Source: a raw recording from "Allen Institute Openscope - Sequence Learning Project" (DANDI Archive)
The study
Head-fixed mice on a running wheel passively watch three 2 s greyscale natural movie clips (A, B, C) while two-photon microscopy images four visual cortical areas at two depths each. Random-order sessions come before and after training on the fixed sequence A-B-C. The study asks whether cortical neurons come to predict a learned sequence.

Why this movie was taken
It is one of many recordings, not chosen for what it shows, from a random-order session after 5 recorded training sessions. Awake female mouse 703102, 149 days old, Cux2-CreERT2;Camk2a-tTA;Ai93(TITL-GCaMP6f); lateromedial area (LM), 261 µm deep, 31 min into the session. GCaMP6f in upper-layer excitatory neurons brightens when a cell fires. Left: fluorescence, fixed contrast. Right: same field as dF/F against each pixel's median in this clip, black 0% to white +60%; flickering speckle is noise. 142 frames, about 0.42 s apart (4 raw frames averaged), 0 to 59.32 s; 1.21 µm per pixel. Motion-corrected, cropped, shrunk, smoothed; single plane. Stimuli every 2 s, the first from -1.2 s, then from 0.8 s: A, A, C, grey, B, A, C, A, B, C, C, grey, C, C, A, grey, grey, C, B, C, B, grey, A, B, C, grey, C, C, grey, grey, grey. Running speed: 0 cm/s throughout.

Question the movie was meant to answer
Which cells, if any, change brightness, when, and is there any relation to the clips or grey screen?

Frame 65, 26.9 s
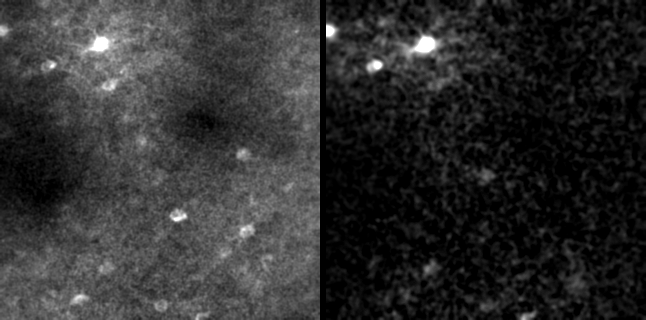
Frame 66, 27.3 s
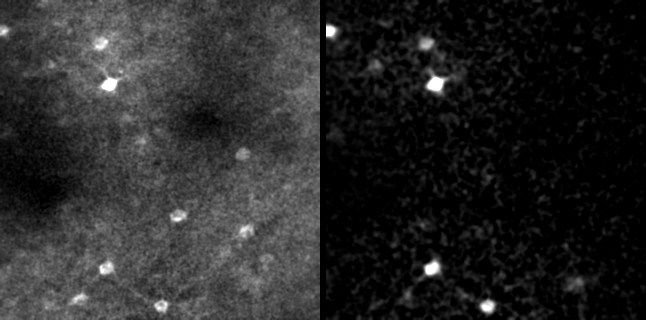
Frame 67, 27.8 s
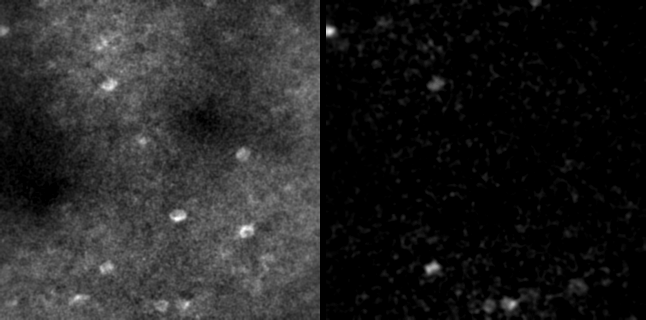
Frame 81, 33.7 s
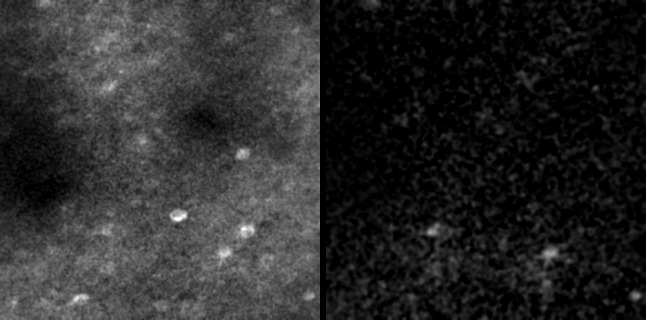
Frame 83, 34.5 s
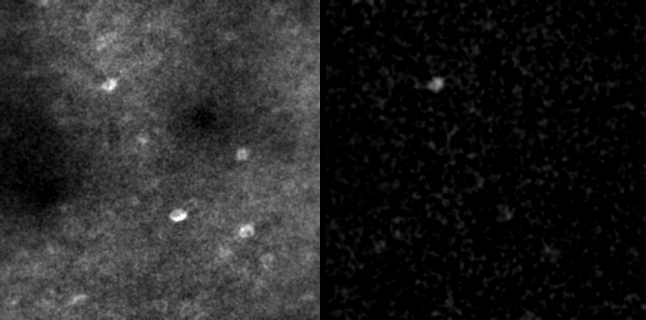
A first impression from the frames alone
A bouton- or spine-sized punctum lights at the same place in three separate grey periods. Frames: a point-like rise appears at what looks like the same position at 21.9, 42.1 and 50.5 s, about 1.1, 1.3 and 1.7 s into grey, and I do not see it in the clip frames shown. The notes do not mention it. The lower-right corner cell is also active at all three times. The top-edge cell is bright at only two of them, so the punctum does not simply follow that cell. Inference: it may be an axonal bouton or spine of a neuron active after clips end. It would then be a sub-cellular element with the late-grey timing suggested for the top-edge soma. Repeated position argues against shot noise, but the signal is faint and was picked after the fact.

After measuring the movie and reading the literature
A tiny spot active only around blank-screen periods
In one minute of imaging in a mouse's higher visual cortex, a spot a few micrometres across, probably a piece of a nerve-cell branch, lit up five times, each time beginning during a blank screen, but in only five of eight blanks, at varying delays, and the preference was not significant at the same place the day before.

The spot is real, but the meaning given to it is not secured. The decisive test, alignment to every grey of the session, cannot be run on 59 s clips, and the one repeat that could be tested came out against it: 0 of 1.

What is seen. At (156, 60.5) px a small element brightens five times at one place, centroids within about 1 px while the field moves about 0.1 px. It measures about 5.6 by 2.4 um, against 14-17 um for a cell body; a short piece of dendrite or axon fits better than a spine, but compartment and parent are untested. The first reader saw three flashes. There are five, and 5 of 5 start in grey at a threshold of z 2.5; at z 4 one crosses on the boundary into a clip. Five of 8 usable greys respond; 3 do not. The spot ranks first in grey preference among 63 active sources. Corrected for that selection, and allowing 0.4-0.8 s for calcium, p is 0.003-0.009 by permuting stimuli and 0.007-0.029 by shifting frames. With no lag it is 0.06-0.20, and shifting whole stimuli gives 0.065.

What it is like. Rises come 0.4 to 1.6 s after grey onset, and one falls in the second of two greys, so neither a crisp OFF response nor a fixed late-grey clock fits. Four greys follow clip C: two respond, two fail. The best-matching cell, in the corner (r 0.54), lacks two of the five events. Five of 63 sources prefer grey at lag 0.4 s, but only two at lag 0.

The day before. The same place, aligned with local r 0.81, has two clear events, one in grey and one 0.1 s after grey ended, and a rise during B centred 3 px away. Preference is not significant (p 0.17-0.35), although an unchanged spot would have been detected about three times in four. No comparable source appears in 3 movies of other mice.

Processing. Averaging, smoothing and shrinking blur the spot but do not create it. The single plane may make a longer process look isolated, and a one-minute excerpt searched afterwards may exaggerate its preference.

Print. Dendrites of this mouse line respond at offset to grey (PMC10192216), and about 10% of V1 layer 2/3 cells are grey-selective before and after training (PMC10849505). Only the instance, one spot in LM, is new. Grey-active process is my best reading at 0.55; chance-timed bursts remain at 0.33.

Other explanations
1. Sparse spontaneous or arousal-linked bursts that happened to fall in grey: 0.33. For: no significant repeat the day before, variable latency, 3 of 8 greys skipped, lag-0 and whole-stimulus shift tests not significant. Against: family-wise p 0.003-0.009 at lags 0.4-0.8 s, 5 of 5 starts in grey. Running is 0 throughout; pupil unavailable, so arousal is untested.
2. Strictly time-locked OFF response: 0.05. Against: rises +0.4 to +1.6 s, one event in the second of two greys, 3 skipped. A loose offset or release-from-suppression mechanism is part of the best explanation and untested.
3. Process of a visible active cell: 0.02. For: corner source r 0.54, highest of the other sources. Against: it lacks the 29.4 and 32.4 s events and has its own at 0.4 s, about 360 um away.
4. Learned prediction or 'missing clip' signal: 0.02. Order is random; no pre-training recording of this field was among the movies.
5. Artefact: 0.03. Field shifts <=0.2 px; two neighbouring steady puncta do not follow it (r -0.02, 0.12). Plane crosstalk should be soma-sized (inference). Processing: averaging 4 raw frames, smoothing and shrinking blur size and time but cannot create a repeated fixed transient; I measured the fluorescence panel, not the median-based dF/F. A single plane hides the parent, so 'isolated spot' may be a cut through a longer process. The one-minute excerpt, and picking the spot afterwards, could have produced an exaggerated grey preference.

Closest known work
PMC10192216 (opened, passages), nearest: Allen OpenScope, same Cux2-CreERT2;Camk2a-tTA;Ai93 line, ROIs of distal apical dendrites and somata; text and Fig. 9 caption report dF/F transients aligned to stimulus offset to grey. Same: line, indicator, sub-somatic ROIs, grey after stimulus. Differs: V1 or unspecified visual cortex in the passages read, ROI averages, block-level offsets, Gabors and flow.
PMC10849505 (opened, passages): mouse V1 L2/3 in sequence learning; 9.4% (129 of 1368) cells before and 10.3% (154 of 1500) after training grey-selective, with temporally specific grey activity. Same: L2/3, passive, grey-preferring minority (here 5 of 63 by another criterion). Differs: V1 somata, gratings, 0.8 s grey at a fixed place.
PMC8397750 (abstract only): sparse, gain-variable responses to natural movies in V1.
PMC12094227 (abstract only): omitted images evoke no discernible spiking; activity ramps between images.
Left as new: only the instance, one sub-somatic spot in LM among 2 s random clips.

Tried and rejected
- Not runnable: all greys of the full session, unsmoothed raw frames, pupil, other planes.
- Came out against: previous-day repeat at lags 0, 0.4, 0.8 s, p 0.25, 0.29, 0.17 (registration +17.8, +8 px, r 0.78; local r 0.81, residual 0.4 px). Power 0.76 is from simulation with Gaussian noise and unchanged amplitude, so it may be optimistic.
- Came out against: family-wise tests at lag 0 not significant; whole-stimulus circular shift 0.065.
- Of 4 other grey-leaning sources mapped onto the previous day, 1, a top-edge source (38,6), repeated (p 0.005, uncorrected), 3 did not (p 0.13-0.38).
- Motion, focus or brightness as cause: no clear relation; the -0.32 with frame similarity may arise because similarity drops when bright cells fire (inference).
- Parent neurite by seed correlation: none; only the spot and the corner source pass.
- AM movie of another mouse without prior training: 64 of 80 event onsets in grey, but 31 fall in one frame, and 0 of 55 sources reach z>2.33. PM movie rec_16014912: 2 of 43 sources do, count p 0.05 and 0.036; none passes family-wise (p 0.14 and 0.07).
- My first draft said five greys follow C; it is four.

